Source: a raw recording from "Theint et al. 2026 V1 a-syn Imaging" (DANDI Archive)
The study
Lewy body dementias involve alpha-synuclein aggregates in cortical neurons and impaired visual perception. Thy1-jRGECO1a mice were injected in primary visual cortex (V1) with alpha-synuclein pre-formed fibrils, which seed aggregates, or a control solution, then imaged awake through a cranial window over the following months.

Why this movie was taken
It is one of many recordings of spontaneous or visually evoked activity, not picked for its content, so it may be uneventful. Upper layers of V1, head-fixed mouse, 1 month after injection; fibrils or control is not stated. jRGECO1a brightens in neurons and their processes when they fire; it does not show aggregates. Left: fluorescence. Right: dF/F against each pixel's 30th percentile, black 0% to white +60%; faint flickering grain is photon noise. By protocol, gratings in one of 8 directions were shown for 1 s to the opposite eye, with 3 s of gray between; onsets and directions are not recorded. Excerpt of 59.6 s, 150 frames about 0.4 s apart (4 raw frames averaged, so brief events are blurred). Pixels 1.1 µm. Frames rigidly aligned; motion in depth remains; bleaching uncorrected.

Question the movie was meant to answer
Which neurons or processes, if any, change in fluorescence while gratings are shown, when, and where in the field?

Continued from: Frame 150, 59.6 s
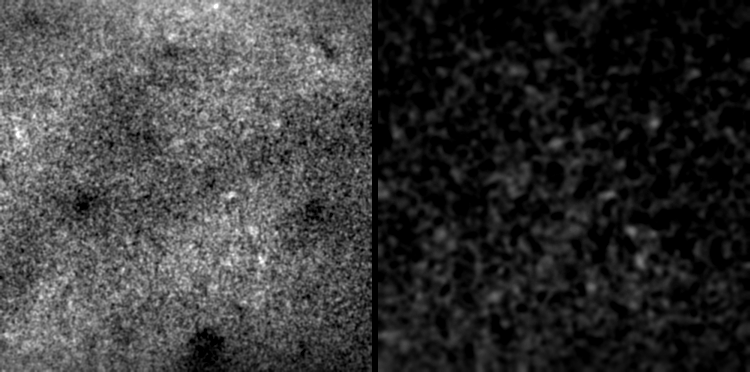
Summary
In upper V1, sparse neurons or processes fire above a diffuse neuropil signal that pools many dendrites and axons. Spiking lets in calcium, which brightens jRGECO1a; the signal fades as calcium is cleared. A ring-like soma right of centre and a left-edge pair fire first, at 0.4 s, and scattered cells follow from 2.0 to 4.4 s and again from 6.0 to 8.4 s, several of them the same cells about 4 s later. Neuropil surges from 10.8 s to about 14% above baseline at 11.6 s, stays mostly raised until 20.4 s and collapses within a frame at 20.8 s. During this surge a left-of-centre cell fires for more than 2 s (12.8–15.2 s), and lower-left and left-edge sites are most active. The field is nearly silent around 21.2, 42.0, 48.4 and 57.6 s and recovers each time. Shared drive, sensory or arousal-related, could cause the diffuse swings. Tissue structure stays stable apart from slight blurring around 12–14 and 17 s, so movement probably contributes little at other times.

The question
The movie answers in good part. Firing at many sites keeps the 4 s grating period throughout: averaged over 48 recurrently active sites, rhythmic power stands out at 4.0 s in both halves of the recording, well above that of randomly shifted firing, and about nine sites individually prefer one phase where two or three would by chance. A clip of the same mouse facing a black screen shows no such peak. The clearest cases are the ring-like soma (0.4, 3.6–4.0, 12.0–12.4, 20.4, 24.0–24.4, 32.0, 35.6–36.4, 40.4 and 56.0–56.4 s) and a far-right cell (2.8–3.2, 6.8–7.2, 18.8, 22.4–23.2, 38.4–38.8 and 50.4–50.8 s, with other events). The left-of-centre cell usually starts near the soma's phase (3.6, 7.6, 19.6, 23.6, 35.6, 47.6 and 55.6 s) but also fires outside it. These cells are probably grating-driven and skip cycles, as direction-tuned cells would. Neuropil follows the period clearly only in the first half. Single events still cannot be assigned to a grating or direction, since onsets and directions are unrecorded. Nor can the movie show any effect of fibrils.

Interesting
1. Sites prefer different phases of the cycle. An upper-right site (bursts at 8.8, 26.0, 28.8, 45.6, 49.6 and 53.6 s, among others) fires about 1.4 s after the ring-like soma's phase, and two right-of-centre cells about 20 µm apart take turns at 32.0 and 36.0 s versus 34.4 s. Delayed or offset responses, or different tuning, could explain this. Confidence is moderate for the phase difference, low for its cause. Recorded onsets with varied grating durations would separate onset from offset responses.

2. Compact firing and neuropil signal come apart: one site bursts against quiet neuropil at 8.8 and 45.6 s, while neuropil rises with few strong profiles at 44.8 and 52.8 s. Diffuse signal may reflect distributed axonal or subthreshold dendritic activity; in other mouse V1 recordings, neuropil answers gratings more reliably than nearby cells [PMC5519560]. Confidence is moderate. Volumetric imaging with a calcium-independent label would separate this from depth motion.

3. Neuropil stays raised from 10.8 to 20.4 s, with slight tissue movement, then collapses while the tissue structure is stable. A bout of running or arousal could do this. Confidence is good that the signal falls, low for the cause. Simultaneous pupil, running and local field potential recordings, with depth tracking, would test it.

